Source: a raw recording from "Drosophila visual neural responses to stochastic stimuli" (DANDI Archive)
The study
The authors alter ion channel expression in single neuron types of the fruit fly motion-detection circuit and ask how the timing of excitatory and inhibitory inputs relates to the speed tuning of motion detection. Mi1 is a medulla neuron that excites the direction-selective T4 cells.

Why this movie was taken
It is one of many recordings of Mi1 neurons in control and manipulated flies, collected to measure their visual responses. This is a living female Drosophila with RNAi against the potassium channel slowpoke in Mi1. One panel shows two-photon fluorescence (930 nm excitation) of GCaMP6f in Mi1 in the optic lobe, brighter when calcium rises. The clip is an excerpt (raw frames 6517-7296 of 11577), with 4 raw frames averaged per movie frame, about 0.31 s apart, 0 to 59.69 s at the stated 13 Hz (the series header says 3 Hz, taken to be an error). Averaging hides faster changes. Visual stimuli were used in the session, but their identity and timing in this clip are not stored. Horizontal stripes or uniform flicker are probably stray stimulus light. Frames appear already motion-corrected, which can leave black margins and jumps. 1 px smoothing, fixed contrast, enlarged 2x; no scale; orientation may be rotated or mirrored.

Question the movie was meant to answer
How does calcium in Mi1 neurons with reduced slowpoke vary over time and place during a visual stimulation session?

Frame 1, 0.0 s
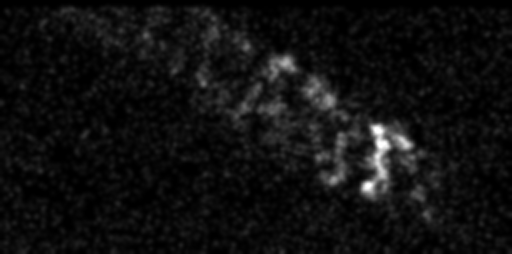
Mi1 neurons repeat once per column across the medulla, each sampling roughly one point of visual space. From other work, L1 releases glutamate at light decreases, and Mi1 probably inverts it through a glutamate-gated chloride channel (PMC6823504). When light increases, L1 hyperpolarises and releases less, so Mi1 depolarises, calcium enters, and its cholinergic synapses in layer M10 excite T4 dendrites (PMC5435463), where differently timed inputs are compared to extract motion direction. Slowpoke encodes the BK potassium channel, opened by depolarisation and calcium together. With less of it, Mi1 would probably repolarise differently, changing the size or duration of its responses and so the timing of excitation reaching T4. GCaMP6f reports calcium, a slower proxy for voltage, and the averaging here blurs it further.

At this moment the Mi1 array is unevenly bright. One neuron shows a thick, beaded process, called its axon below, with swellings along it and at both ends. This is probably only the bushy terminal part of Mi1 around M8–M10, the largest mass of its arbors (PMC6079023), rather than a whole cell: the process is about one and a half column spacings long, whereas in a control recording a long thin axon spans about four spacings between one arbor layer and the next. A neighbouring column runs parallel but much dimmer, and a band of patchy arbors continues along the neuropil. The bright cell may hold more calcium, but stronger GCaMP expression or better focus could look the same. One frame cannot reveal any effect of the knockdown.

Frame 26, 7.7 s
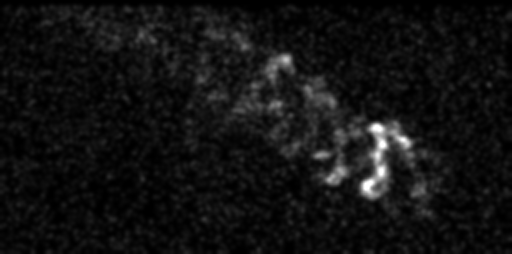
The brightest Mi1 neuron goes through a calcium fall and recovery that the column beside it does not share, although a farther column partly does. All columns dim briefly at 0.6–0.9 s for unclear reasons, then the bright neuron gains about two thirds to a peak at 1.8 s, with the nearer arbor cluster on the band's outer edge and, less strongly, the neighbour. The bright cell's signal halves by 3.7 s, stays low to 6.8 s and regains most of its loss by 7.7 s. The nearer outer-edge cluster also falls to less than half but has barely recovered, while the neighbouring column changes little.

The bright cell's axon and both ends dim and recover together, as expected if a voltage change spreads through its whole terminal arbor rather than calcium entering at one synapse. Probably light dimmed over more than one point, so L1 released more glutamate there, then brightened again first at this cell's point; the unrecorded stimulus leaves this a guess. Expression cannot change this fast, and the arbor keeps its outline through the dip while the neighbour holds steady, so calcium explains it better than a focal shift. Without a control, the several-second low phase cannot be attributed to slowpoke loss.

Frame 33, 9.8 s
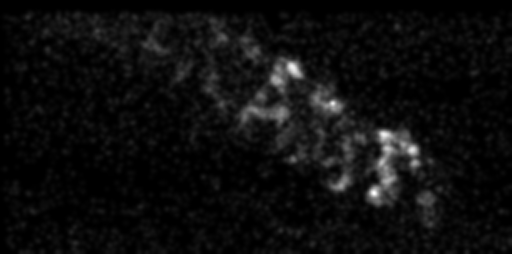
The bright Mi1 neuron holds its recovered calcium only briefly and then lets about a fifth of it go, while a farther column starts to gain signal. Its axon and both ends are strongest at 7.7–8.0 s, weaken by 8.9 s and stay near that level through 9.8 s, still well above the neighbouring column. This probably means that light at its point eased slightly, or that the response to an earlier increase is settling. The array shows no common rise, so there is no sign of a full-field response.

At 9.8 s the farther arbor cluster and a branching neurite below it brighten together, after a slow gain since 8.9 s. Parts that brighten together are probably one Mi1 terminal arbor taking up calcium. The neurite was already faintly present, so its appearance need not mean a new plane. The motion-correction margin does widen at the same moment, so the brain has moved and refocusing may add to the gain. Movement is not enough to explain it fully, since a shift of similar size at 2.8–3.1 s left this cluster dim. The bright cell looks more diffuse at 9.8 s but loses little total signal. Nothing here can be attributed to slowpoke loss.

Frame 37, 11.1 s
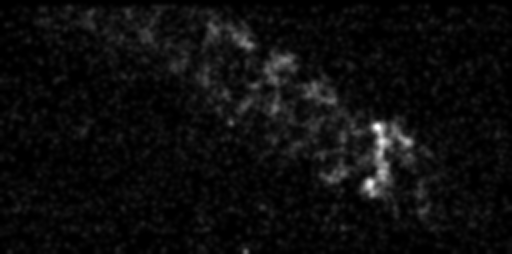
The column at the farther outer-edge cluster probably has a brief calcium transient while the brain moves and settles back. Its arch-shaped arbor is strongest at 10.2 s, nearly as bright at 10.5 s, and has lost more than half its signal by 11.1 s. The branching neurite beneath it rises and falls with it frame by frame, which suggests one Mi1 terminal arbor filling and clearing as a unit. A fall within about 0.6 s is at the quick end of what GCaMP6f can report, so the loss of signal may be partly optical.

The nearer outer-edge cluster rises less and then falls in the same frames. The motion-correction margin widens and narrows over exactly this second, so refocusing remains a serious alternative for both. The brightest Mi1 neuron argues against a simple change of plane across the array: it holds nearly steady from 9.8 to 11.1 s, at about two thirds of its earlier peak. The neighbouring column fades slightly. Brain movement in a live fly often comes from muscle contraction or pumping of the gut, though neither is visible. The local rise fits a light increase at the farther column's point, but the stimulus is unknown and slowpoke's role untested.

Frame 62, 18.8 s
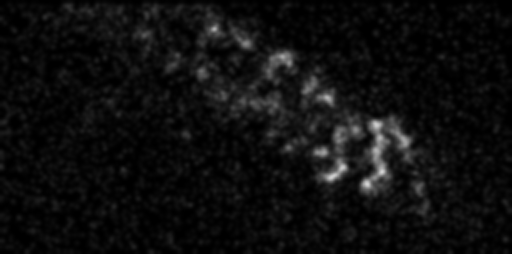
The Mi1 neuron beside the brightest one gains signal over several seconds, so the two columns become more alike. At 11.1 s little more than its faint hooked end stood out. Its axon is traceable by 12.3 s, and after a weaker moment near 14.2 s it strengthens to a peak at 16.9 s and remains fairly bright at 18.8 s. The brightest neuron fluctuates instead around a lower level: it is weakest at 14.2–14.5 s, recovers at 15.1–15.7 s together with its neighbour, dips again at 16.3–16.6 s, and has another brief low at 18.5 s.

The columns are therefore partly in step and partly independent. Different light histories at their two points, each relayed through L1 inhibition, would fit the lasting gain in only one of them, while the rise at 15.1 s could be a light increase that reaches both. GCaMP6f can rise much faster than the neighbour's slow gain, so a calcium explanation needs slowly changing or repeated input. Focal drift could add to it, since the second axon also becomes more complete. The nearer outer-edge cluster brightens with the neighbour at 16.9 s, but no single response spans the array, and the slow rise cannot be assigned to slowpoke loss.

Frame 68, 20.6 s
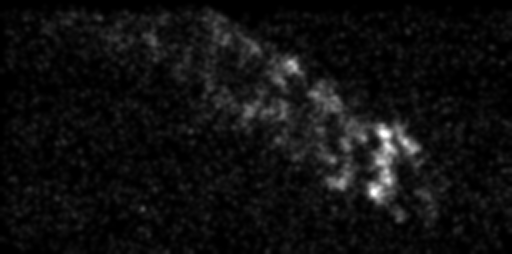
The brightest Mi1 neuron probably goes through a brief calcium transient. Its axon and both ends brighten together from 19.1 s, peak at 19.7 s about 70% above their 18.8 s level, and have lost less than half of that gain by 20.3 s. A rise within a second and a slower decline fit GCaMP6f following a short depolarisation, as when light increases at this cell's point and L1 inhibition relaxes. The axon was already well outlined at 18.8 s but much dimmer, so focus alone is a weaker explanation.

The immediately neighbouring Mi1 does not join in, and its hooked end fades modestly. The two outer-edge clusters farther along do brighten, by about 40–50%, and reach their strongest at 20.0 s, one frame after the bright cell. A light increase covering several points but missing the neighbour's could do this, which argues against a uniform flash or a general gain in signal. The short side branch next to the bright cell's upper end rises in the same frames and by nearly the same fraction, which suggests that it belongs to that cell.

At 20.6 s the whole array shifts and blurs, so the brain has moved and further dimming there cannot be read as calcium decay. Without a control, the transient's duration cannot be linked to slowpoke.

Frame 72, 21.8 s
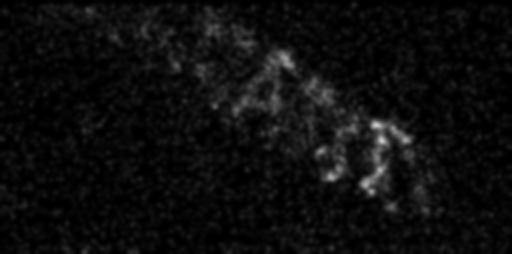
The brightest Mi1 neuron probably lets its calcium fall over about a second. Its axon and both end arbors stay strong at 20.9 s, then dim stepwise to 21.8 s, when the axon remains continuous but weaker. Simple blur should have widened it, yet it looks thinner and crisper. A depolarisation ending as L1 inhibition returns would produce this, with GCaMP6f adding its own decay time. Continued movement is the main alternative, because the array keeps shifting and side branches change outline.

The neighbouring Mi1 follows a different course at first: its axon and hooked terminal sharpen and brighten at 20.9 s, probably from refocusing, then weaken too. Arbors farther along the band also fade modestly by 21.5–21.8 s, so part of the decline is shared, either from a wider light decrease or a change in plane.

By 21.8 s the short process beside the bright cell's upper arbor appears to join it, suggesting it is that cell's own branch, though overlap remains possible. The decay cannot be tied to slowpoke loss.

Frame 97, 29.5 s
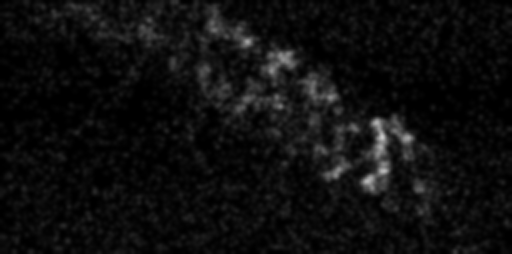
The brightest Mi1 neuron probably completes a slow calcium fall and recovery that ends in a brief rise shared with neighbouring columns. Its axon and both ends are weakest at 23.1 s and partly back by 24.3 s. They jump to their strongest at 26.5–26.8 s, at more than twice the low, drop within 0.3 s, and are low again by 28.9 s apart from one smaller rise at 28.3 s. The neighbouring Mi1 keeps or slightly gains signal through the dip, then peaks with the bright cell at 26.5 s and weakens with it afterwards.

The two columns therefore differ during the slow dip but join at the peak. A light increase reaching both points, each relayed by relaxing L1 inhibition, could produce the shared rise. The nearer outer-edge cluster brightens at the same time and stays high through 28.3 s with strong fluctuations, while the farther one rises only at 27.7 s. Such staggering could reflect light reaching different points at different times. The array also shifts sideways at 26.5 s, so movement may exaggerate the jump.

The bright cell's side branch dims and brightens with its axon throughout, which supports shared ownership although a gap sometimes separates them. The neighbour's hook later flattens into a short bar, so a tilt of the plane may explain part of its loss.

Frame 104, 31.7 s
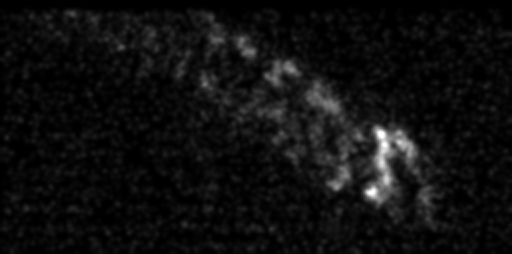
The brightest Mi1 neuron probably depolarises again, and this time its calcium stays raised. Its axon and both ends are moderate at 29.8 s, jump by 30.2 s and are strongest at 30.5 s, at about twice the starting level. They ease until 31.1 s, then begin to climb again by 31.7 s. A rise within two frames fits GCaMP6f reporting a relaxation of L1 inhibition after a local light increase; the partial decline followed by a renewed gain could reflect lasting or repeated input.

The two arbor clusters along the outer edge of the band start to brighten one frame earlier, at 29.8 s, and by 31.1 s have lost their gain while the bright cell stays high. Light features reaching different points at different times could cause this order, but it is too brief to show a moving stimulus. The neighbouring Mi1 rises only slightly, although its axon becomes traceable at 30.8–31.1 s, probably through focus.

The side branch brightens with the bright cell in every frame and meets its upper end at 30.8 s, strengthening the idea that it belongs to that cell. The array shifts again at 31.4–31.7 s, yet the bright cell's signal does not fall, so movement is not what keeps it high. Slowpoke's role remains untested.

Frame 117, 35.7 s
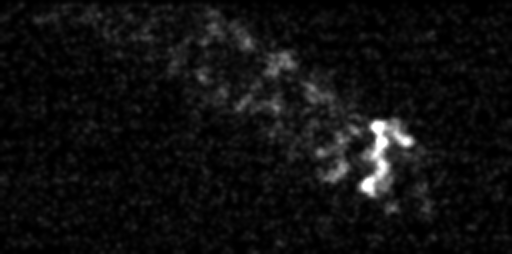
The brightest Mi1 neuron raises its calcium in a step and then holds it, at about the same level as its earlier short peaks. Its axon and both ends are uneven until 33.2 s, jump by about a quarter at 33.5 s, and stay near that level through 35.7 s. They remain bright at 34.5 s although the axon looks smeared, so sharper focus alone is a poor explanation. What is new is the duration of the high phase rather than its height. In other work, Mi1 calcium rises transiently at light onset and then settles to a sustained plateau while the light stays on (PMC13211874). Lasting light at this cell's point, or repeated increases arriving before calcium clears, would both keep L1 inhibition low and fit the plateau.

Arbors along the outer edge of the band fade by about a third meanwhile, and the neighbouring Mi1's hooked end peaks for only one frame at 33.5 s, so the sustained signal is local, not a full-field response. The side branch brightens and stays bright with the cell and touches its upper end at 35.1–35.7 s, strengthening the case that it belongs to that cell. Slowpoke loss might prolong depolarisation, but nothing here tests that.

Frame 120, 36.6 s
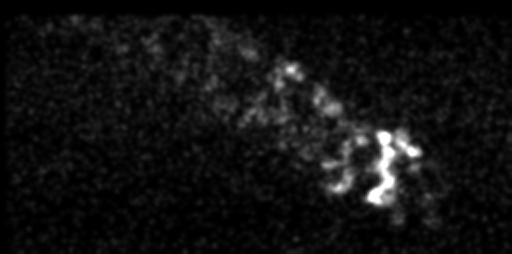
The brightest Mi1 neuron holds its calcium high while the brain moves again, and several other columns gain signal with it. Its axon and both ends look smeared at 36.3 s and compact again at 36.6 s, but their total signal rises by about a tenth at 36.3 s and stays there, so there is no sign of calcium leaving and re-entering. The lasting plateau suggests the depolarising input to this cell continues or keeps repeating.

The neighbouring Mi1 and the two arbor clusters along the outer edge of the band brighten by roughly a third to a half in the same frame, 36.3 s, while the image is still blurred. Blur spreads light rather than adding it, and the gains persist at 36.6 s after the array has shifted much farther, as the wide motion-correction margin shows. Refocusing is therefore not a sufficient explanation, and a modest calcium rise in several columns is likely, perhaps from a wider light increase relaxing L1 inhibition at many points. A new plane may still contribute, since the neighbour's axon and short side process become traceable only at 36.6 s. The bright cell's side branch stays bright with it; the gap seen at 36.6 s probably reflects the plane. Slowpoke loss is not tested.

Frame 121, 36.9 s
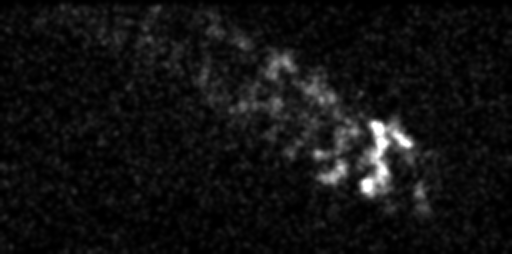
The brightest Mi1 neuron keeps its calcium high while the brain makes another quick movement. The whole array shifts together within one frame and the motion-correction margin narrows. This cell's axon and both ends lose only about a tenth of their signal, but its lower swelling now appears as a round bulb almost detached from the axon. Calcium cannot rearrange an arbor in 0.3 s, so a slightly different plane is probably cutting through the same process. The small loss therefore need not mean that its depolarising input has eased.

The neighbouring Mi1's axon becomes patchy and its hooked end broadens without losing signal. The two arbor clusters along the outer edge of the band look blurred but keep about half or more of what they gained at 36.3–36.6 s. Signals that survive two quick shifts in opposite directions are hard to explain by focus alone, which supports a modest calcium rise in several columns beneath the movement. The bright cell's side branch stays bright as a more continuous rod with a faint bridge toward the upper axon, consistent with being part of that cell.

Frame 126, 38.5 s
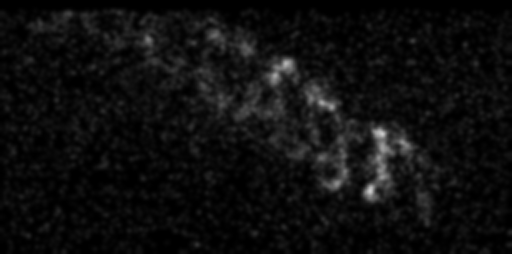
The brightest Mi1 neuron probably ends its long high-calcium phase. Its axon, both end arbors and the side branch are still near their strongest at 37.2 s, then dim stepwise to a much lower level by 38.5 s, though the axon stays continuous and narrow. A fall over about 1.3 s throughout the cell fits L1 inhibition returning as light dims at its point, or repeated light increases stopping, with calcium clearance and GCaMP6f unbinding setting part of the pace.

The two arbor clusters along the outer edge of the band hold steady or sharpen by 38.2–38.5 s, so a general loss of signal is unlikely. The neighbouring Mi1's terminal fades until about 37.8 s, then reappears as a thin hook with a traceable axon. That change of outline, and the widening motion-correction margin, suggest a plane shift that may exaggerate the bright cell's fall.

The side branch meets the upper arbor at 37.2 and 37.8 s and dims in parallel, favouring shared ownership. Without a control, the decay cannot be tied to slowpoke loss.

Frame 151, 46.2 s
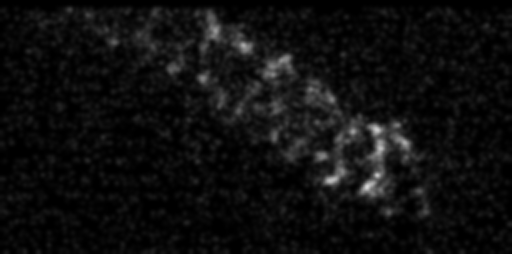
The brightest Mi1 neuron stays at a low calcium level for most of this stretch, with two small, partly shared recoveries. Its axon and both ends lose more signal until 39.1 s, recover by about a third at 40.0–40.9 s to only half their recent plateau, are low again from 42.5 to 44.0 s, and gain modestly by 46.2 s. The clearest event is elsewhere: the nearer outer-edge arbor cluster almost doubles within one frame at 40.0 s, then fades over about 1.5 s. A sudden rise and slower decline fit GCaMP6f following a local light increase that relaxes L1 inhibition, and the bright cell's smaller rise in the same frame suggests that the increase reached it weakly.

The low phase is probably a real fall in calcium, because the bright cell's beaded axon keeps its outline while dim. Thin neurites seen only around 39.7 s show that the plane also moves. The neighbouring Mi1 rises a little at 40.0 s and brightens with the bright cell at 45.5–46.2 s, when its axon can be followed to an upper arbor, while the outer-edge clusters stay fairly dim. That could be a light increase limited to the two columns. The side branch again dims and recovers with the bright cell. Slowpoke's effect remains untested.

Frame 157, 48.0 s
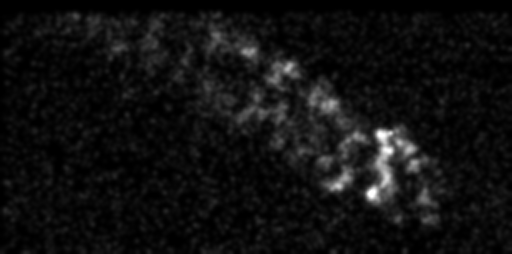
The brightest Mi1 neuron probably depolarises again after a brief calcium dip. Its axon and both end arbors weaken to a low at 47.1 s, begin to recover at the ends by 47.4 s, gain along the axon at 47.7 s and are strongest at 48.0 s. A rise along the whole cell within two or three frames fits GCaMP6f following a local light increase that relaxes L1 inhibition. The gain has begun at 47.7 s, when the array is smeared, so sharper focus is unlikely to be its only cause.

The neighbouring Mi1 does not follow: its axon stays traceable until 47.4 s, loses definition at 47.7 s, and its terminal hook returns at 48.0 s no brighter than at the start. The nearest outer-edge cluster gains modestly, so a slightly wider response is possible. However, the margin widens and the bright cell's lower terminal changes from an open loop at 47.4 s to a compact bulb, so a plane shift probably exaggerates the final jump.

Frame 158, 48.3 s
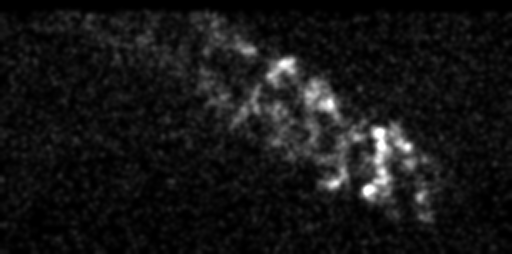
All the visible Mi1 columns gain signal at once while the brain probably moves again. The brightest neuron's axon and both ends rise by a further quarter, although the axon has changed from a bent process to a straighter, beaded one. Because the signal survives this change of view, the rise that began before 48.0 s looks less like a product of focus alone and more like a depolarisation still reported by GCaMP6f.

The two arbor clusters along the outer edge of the band change most, gaining about 70–90% within 0.3 s, and the neighbouring Mi1 gains about a fifth to a third. This is the best candidate so far for a response shared by several columns, as when light increases over many points and L1 inhibition relaxes at each. The dark surround does not brighten, so stray light is not the cause. Refocusing is the main alternative, because the nearer cluster now shows a faint process running inward, the neighbour's axon becomes a thin line and a forked neurite appears farther along. Movement and a shared calcium rise cannot be separated from this step alone.

The side branch brightens with the bright cell, as expected if it belongs to it, although a gap now separates it from the upper end.

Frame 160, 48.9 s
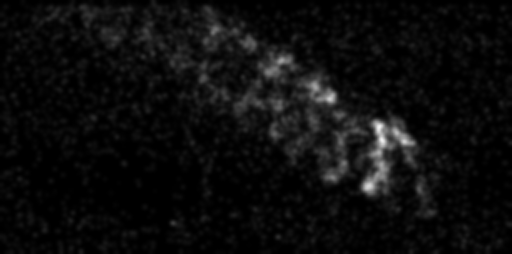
The Mi1 array loses signal in several columns at once, through brain movement, a shared calcium fall, or both. The brightest neuron's axon and both ends are still strong at 48.6 s, then lose about a third by 48.9 s. The two arbor clusters along the outer edge of the band lose about 40% in the same step, the nearer one after its strongest moment at 48.6 s. Light dimming over several points would let L1 inhibit these columns together, but such a large fall within one frame is fast for GCaMP6f clearing after a sustained rise. The motion-correction margin has also closed, and the background is darker, so less stray light may contribute slightly.

The neighbouring Mi1's hooked end weakens already at 48.6 s and further at 48.9 s, yet its axon can still be followed, which points to a changed plane. The side branch falls in the same step as the bright axon, by about a fifth, and becomes a continuous rod. It dims slightly less, but moving together still fits a branch of the same cell seen in a different plane.

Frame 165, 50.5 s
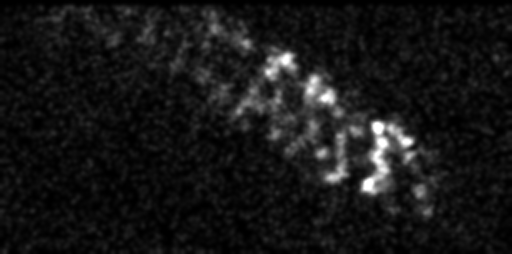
The brightest Mi1 neuron and its neighbour probably depolarise again, before the farther column gains signal. The bright cell's axon and both ends strengthen steadily from 48.9 to 49.8 s. The neighbouring Mi1's hooked end nearly doubles over the same frames, so this rise is shared by the two columns. The nearer outer-edge cluster is diffuse and dim at 49.2–49.5 s and follows by 49.8–50.2 s, while the farther one stays dim. A light increase relaxing L1 inhibition at one point after another would fit this order, although uneven refocusing could also produce it.

The last step is different: between 50.2 and 50.5 s the farther cluster more than doubles and the nearer one gains about 40%, while the bright cell and its neighbour rise by only about a tenth. The motion-correction margin changes little, so movement is a weaker explanation than it was at 48.9 s, and a fast calcium rise in the farther columns is likely.

By 49.8 s the neighbour shows an upper process, an axon, a patch beside mid-axon and the hooked end. These have brightened together, so they are probably parts of one Mi1 terminal arbor, although the patch is not clearly joined to the axon. Slowpoke's contribution remains untested.

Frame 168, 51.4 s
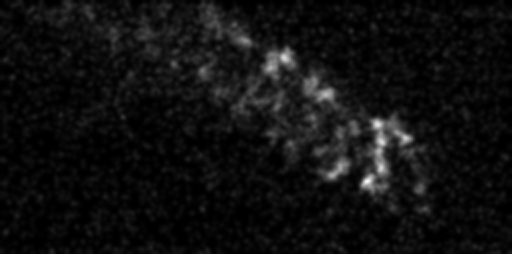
The Mi1 columns lose signal one after another, probably because the brain is moving again, with a shared calcium fall likely to contribute. The nearer outer-edge arbor cluster is still strong at 50.8 s, turns diffuse and dimmer at 51.1 s, and is weaker still at 51.4 s. The brightest neuron dips at 50.8 s, has bright ends again at 51.1 s and then dims along its axon and both ends, to about two thirds of its 50.5 s level. Light decreasing at different points at different times, restoring L1 inhibition, could give this order. However, the motion-correction margin closes during the same interval, as in the shared drop at 48.9 s, and the axon turns from bent to beaded to straight, so a plane change probably explains part of the loss.

The neighbouring Mi1 loses about a third of its signal along the axon but only about a fifth at its hooked end, which suggests partial loss from the plane. At 50.8–51.1 s its mid-axon patch almost reaches the axon, supporting the idea that it is a side branch of the same terminal arbor. Slowpoke's effect remains untested.

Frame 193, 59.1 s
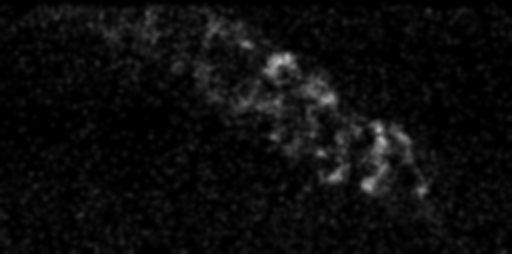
The brightest Mi1 neuron falls to its lowest sustained calcium level, then recovers in steps that other columns partly share. Its axon and both ends drop by about 40% in one frame at 51.7 s, stay low through 53.5 s, and climb with small peaks at 55.1 and 56.9 s to a maximum near 58.2 s, before falling back by 58.8–59.1 s. The neighbouring Mi1 recovers earlier, with its most complete axon and strong hooked end at 53.8–55.1 s. It shares the peak at 56.9 s, then fades as the bright cell reaches its maximum. Different light histories relayed through L1 would explain columns that agree at some moments and part at others. The bright arbor keeps much of its outline while dim, so a tilting plane is unlikely to explain its whole course.

The outer-edge clusters also gain, the farther one from 52.9 s and both most strongly at 58.5 s, so part of the late rise is shared over several columns.

The neighbour's mid-axon patch curves toward its axon at 55.4 s, as expected of a side branch. At 59.1 s the bright cell's side branch appears to continue as a thin process to a small bulb. The branch rises and falls with the bright axon, whereas the bulb follows it only loosely, so the thin process and bulb probably belong to the next Mi1 and overlap the branch. Slowpoke's effect remains untested.

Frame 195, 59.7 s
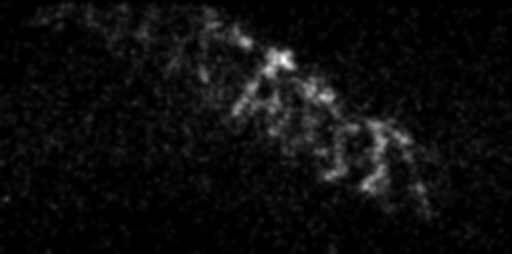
The Mi1 column at the farther outer-edge cluster probably has a local calcium rise. Its arch-shaped arbor becomes a compact knot about 50% brighter by 59.7 s, while a beaded process below it gains signal from 59.4 s and is continuous with it by 59.7 s. The two gain together, as they did at 10.2 s, which fits one Mi1 terminal arbor filling with calcium as light increases at its point and L1 inhibition relaxes. The process crosses the band over about the length of the brightest neuron's axon, supporting the earlier idea that it is that column's axon. A change of plane may still help to sharpen the knot.

Elsewhere the changes are smaller. The neighbouring Mi1's axon joins its upper process to its hooked end, and the brightest neuron's ends flare at 59.4 s and then even out, while both gain slightly, so any shared response is weak. The thin process beyond the bright cell's side branch now continues past the bulb, so that bulb is probably not the end of that neighbouring Mi1.

Calcium in these columns probably varies largely independently, but movement, the unrecorded stimulus and the missing control leave slowpoke's effect unresolved.

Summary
Each Mi1 neuron serves one medulla column. From other work, light increases relieve L1's glutamatergic inhibition, so Mi1 depolarises, calcium enters and its M10 synapses excite T4. GCaMP6f reports that calcium. The band in view is probably one stratum of Mi1 terminal arbors, around M8–M10, not whole cells: thin axons leave its inner edge, as from a similar band in another slowpoke-knockdown fly. One Mi1 dominated for much of the clip. It peaked at 1.8 s, was low from 3.7 to 6.8 s, and peaked again at 7.7–8.0, 19.7, 26.5 and 30.5 s. Its longest high phase ran from 33.5 to 37.2 s, before a fall by 38.5 s. Lows at 23.1, 42.5–44.0 and 51.7–53.5 s were each followed by recovery. Its axon, both ends and side branch rose and fell together almost perfectly. The neighbouring Mi1 and a farther column each varied as units too, but mostly on their own time courses. The brain moved repeatedly (2.8, 9.8, 20.6, 36.3–36.9, 48.0–48.9 s), changing outlines and adding to some abrupt changes.

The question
Largely, for calcium in place and time. Mi1 signal varied over about one to several seconds, by about threefold in the dominant cell between 53.5 and 36.6 s. Parts of one arbor were tightly correlated (about 0.97 within the dominant cell), whereas that cell correlated only about 0.3 with its neighbour and near zero with the farther column. Neither bleaching nor a uniform change of plane produces such a pattern, and the dominant arbor kept its outline when dim, so calcium probably explains most of its slow changes. Several columns also rose together, most clearly at 26.5, 36.3, 48.3 and 58.5 s, but no response covered the whole array evenly, and the rise at 48.3 s coincided with movement. The movie cannot link calcium to visual events or slowpoke loss. Two other knockdown flies showed larger swings than the one control examined, but planes, contrast and stimuli were not matched, and averaging hides fast kinetics.

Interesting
First, neighbouring Mi1 columns behaved largely independently over seconds, while in another slowpoke-knockdown fly most columns of a similar band rose and fell together severalfold. Local versus wide-field light, or a brain-state signal reaching all columns, could explain the difference. I am fairly confident of the independence, not of its cause. Recording both situations with known single-column and full-field stimuli would test it.

Second, the dominant Mi1 stayed bright for almost four seconds (33.5–37.2 s). In other work, Mi1 calcium settles to a sustained plateau while light stays on (PMC13211874), so lasting or repeated input may suffice; prolonged depolarisation after BK loss is also possible. I am confident of the high signal, but not of its cause. Timed light steps, voltage imaging and comparison with control and slowpoke-rescue flies would help.

Third, the dominant cell repeatedly fell to about its neighbour's level, near 53 s for instance, and climbed back. Fixed expression differences alone cannot explain this, and the recoveries argue against bleaching or steady drift. Confidence is moderate. Recording the same columns in darkness and steady light, with a calcium-insensitive red marker and the fly's movements tracked, would show how much is visually driven.

